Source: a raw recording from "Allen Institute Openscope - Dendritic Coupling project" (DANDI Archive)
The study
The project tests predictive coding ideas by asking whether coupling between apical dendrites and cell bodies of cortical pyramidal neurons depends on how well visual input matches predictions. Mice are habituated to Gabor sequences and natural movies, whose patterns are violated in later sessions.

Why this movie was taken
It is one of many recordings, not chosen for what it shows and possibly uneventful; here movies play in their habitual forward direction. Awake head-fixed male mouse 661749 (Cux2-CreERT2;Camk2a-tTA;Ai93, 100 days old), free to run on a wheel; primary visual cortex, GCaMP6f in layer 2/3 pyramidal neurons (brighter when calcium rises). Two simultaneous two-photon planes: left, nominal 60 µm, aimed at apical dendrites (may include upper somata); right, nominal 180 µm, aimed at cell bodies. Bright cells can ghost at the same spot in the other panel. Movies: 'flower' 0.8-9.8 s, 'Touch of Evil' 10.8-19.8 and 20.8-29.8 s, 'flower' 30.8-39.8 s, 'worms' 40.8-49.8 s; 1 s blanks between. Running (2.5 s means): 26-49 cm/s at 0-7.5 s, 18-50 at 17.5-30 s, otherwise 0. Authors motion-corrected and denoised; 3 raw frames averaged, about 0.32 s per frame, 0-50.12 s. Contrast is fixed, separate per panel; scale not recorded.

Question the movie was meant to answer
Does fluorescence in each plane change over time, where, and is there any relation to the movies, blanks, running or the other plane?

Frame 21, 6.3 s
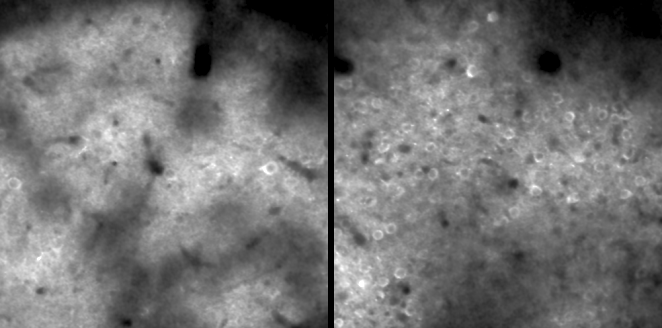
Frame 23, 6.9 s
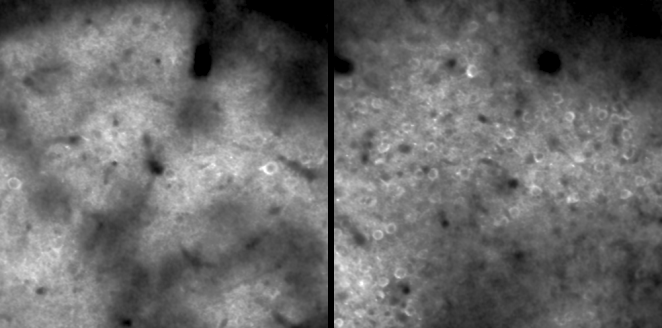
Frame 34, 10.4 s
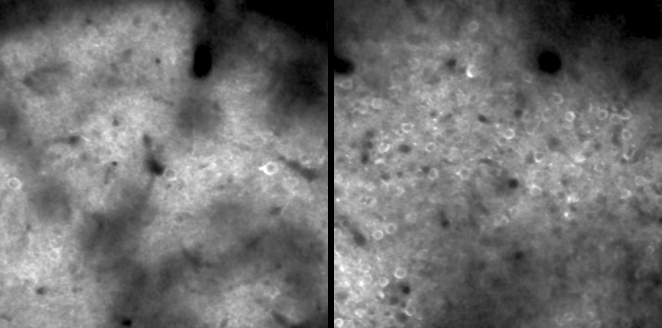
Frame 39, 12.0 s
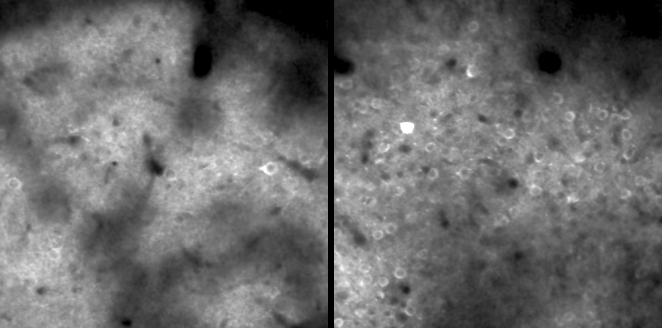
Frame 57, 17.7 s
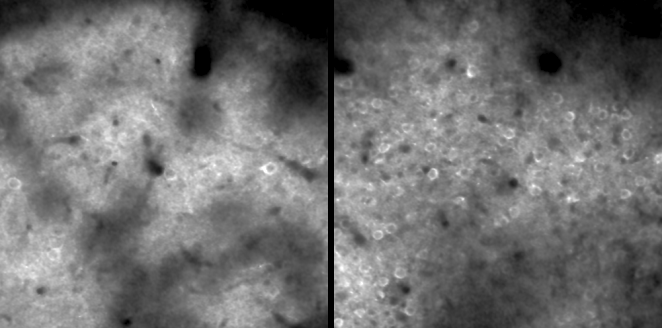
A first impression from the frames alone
The blank response looks largest in the two blanks that lead into 'flower'. The frames show saturation around 0.6-1.3 s and again at 30.9-31.2 s, both at a blank-to-'flower' transition. The flashes before 'Touch of Evil' (10.4, 20.5 s) and 'worms' (40.7 s) are weaker. Running alone does not explain this, because the mouse was also running at 20.5 s. Inference: either the first 'flower' frames add to a blank response, or the cell's anticipatory drive depends on which movie is due. The second would be directly relevant to predictive coding. There are only two flower onsets, and both come with running or its recent end.

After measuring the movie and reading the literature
Blank-screen cell follows running, not the next movie
One visual-cortex cell in one mouse flashes when the screen goes blank between movies; the flash was biggest before the 'flower' movie in this recording, but what looks like the same cell on two other days suggests that its size goes with running rather than with which movie comes next.

Three tests that matter could not be run: the full session with every blank sorted by running, preceding and next movie; unaveraged frames to split the response at movie onset; and a check of whether the movie order was predictable. What follows rests on 15 complete blanks in three clips of one mouse.

The first reader saw something real. One cell body in the deep plane stays dark through the movies and lights up in each one-second blank. The two blanks leading into 'flower' are the largest of five: 1307 and 1338 raw units, against 320, 728 and 427, after correcting for clipping. The difference is visible before 'flower' starts, so its opening frames are unlikely to be the main cause.

The flower reading does not hold up. In this clip, next movie, previous movie and running are tangled. The same mouse was filmed a week earlier and about two weeks later, and a soma at the matching place again responds at blanks; the match is secure for day 116 and probable for day 93. On day 93 the one blank leading into 'flower' gave nothing (5), while two blanks with the same movie on both sides went opposite ways: -3 standing, 240 running. On day 116 the cell reached 693 with no 'flower' shown.

Counting all three clips, 8 of 8 blanks begun while running gave a response and 3 of 7 begun while standing did; within each clip every running blank was larger. Allowing for five ways of assigning speed, chance is about 0.0065. Against this, three of the five definitions fail on day 100, the cell also responds at rest that day, including a steep rise in the last, truncated frame, and speed does not rank the running responses. Earlier onset after 'worms' clips suggests that the outgoing picture matters, but the split weakens with another threshold.

Seen: blank-locked responses that go with running. Inferred: an offset response enlarged by locomotion or arousal. Untested: the mechanism, including a mismatch signal for visual flow that stops during running. No claim is made for other cells or mice.

Could processing have produced it? Clipping hides rather than creates the difference, and averaging three frames blurs timing, not sixfold-to-zero amplitudes. Denoising and motion correction cannot be checked without the raw stack, but the change is confined to one soma and plane-wide brightness does not follow it. The 50 s excerpts are the main weakness: few blanks, one cell.

The nearest paper opened, PMC8655498, already shows V1 responses to a stimulus stopping that grow with running. What remains is a single cell of this kind, apparently kept over 23 days.

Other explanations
Probabilities are rough and not exclusive.
1. Anticipation of 'flower' or of the next movie: about 5%. For: largest 2 of 5 on day 100 (AUC 1.0), rising before onset. Against: 1 of 1 flower-preceding blank silent on day 93 (AUC 0.25); 693 without flower on day 116; opposite outcomes for two ToE->ToE blanks. Whether the order was predictable to the mouse could not be checked; the record gives no rule.
2. First flower frames add to the response: about 6% as the main cause; a small addition on day 100 is not excluded. For: peak about 0.1 s after onset. Against: difference visible before onset; other blanks peak in the same range; no response around flower onset on day 93.
3. Preceding movie sets the amplitude: about 20% as the main cause, more likely a contributor. For: day 100, post-ToE 728 and 1338 against post-flower 320 and 427, as complete as running; day 116, none after two clips ending in reversed ToE. Against: day 93, post-ToE 5, -3 and 240; post-flower 237.
4. Visuomotor mismatch (visual flow stops while running): about 15%, a form of the running account that these data cannot separate from gain.
5. Processing or display artefact: under 3% (see full report). Whole deep-plane brightness changes do not follow the responses.
6. Day-93 soma is a different blank cell: about 20%. Then days 100 and 116 remain (p=0.01), the direct silent-before-flower counterexample is lost, and day 116 still shows a large response without flower.

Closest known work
Nearest: PMC8655498 (opened, passages): V1 units respond strongly when drifting gratings unexpectedly stop, enhanced during running, explained by visual tuning plus locomotion. Same: response to visual change ceasing, larger with running. Differs: gratings freeze rather than go gray; electrophysiology. Left as new: one layer 2/3 cell, almost exclusively active at movie-to-blank transitions, apparently re-found over 23 days.
PMC11289260 (opened, passages): locomotion changes offset dynamics; stationary responses often dip below baseline, locomotion ones decay steadily. Differs: dot fields; the reported effect is not a larger offset peak, so support is only general.
PMC10192216 (opened, passages): transients at offset to gray in the forerunner dataset. Differs: Gabors and visual flow, not movies.
PMC5030095 (opened, passages): locomotion modulates excitatory cells on gray screen. Differs: not offset-locked.
PMC5946730 (opened, passages): diverse locomotion effects on pyramidal cells under gray screen, stronger sensory responses on average.
PMC4537103 (opened, one passage; abstract): rebound depolarisation after a flash in awake V1. Differs: brief flashes.
PMC13496207 (opened, passages): interval ramp-up cells in PM/PPC read as timing, not prediction.
PMC8397750 (abstract only): movie responses stable in time but not in gain across weeks.
PMC10849505 (abstract only): activity at the time of an omitted expected stimulus; nearest predictive rival.

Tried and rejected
- Clipping as the source of the difference: refit and left-panel ghost keep the two flower blanks on top; the ring-only refit agrees (1045, 311, 863, 1133, 434).
- Speed definition: five tried. Blank-onset bin and its mean with the next bin separate 3 of 3 movies; movie-onset bin 2 of 3; preceding bin and maximum only day 93, and there by a trivial 5 against -3.
- 4-of-5-blanks scan: only this soma passes in the main movie (6.8; its neighbour 1.6); nothing above 0.41 elsewhere, but it misses the same cell on other days.
- Relaxed 2-of-5 scan: re-finds the cell in both same-mouse movies, but shifted controls give up to 41 false hits, so other hits were not pursued.
- One day-93 event outside the blanks (3.2 s, about 80 units, under 5 MAD) is displaced about 5 px and looks like a neighbour.
- Whole-field deep registration of day 93 was poor (r 0.29); the local one is improved but not secure.
- Not possible: unaveraged frames, pupil, full session, movie-order rule.

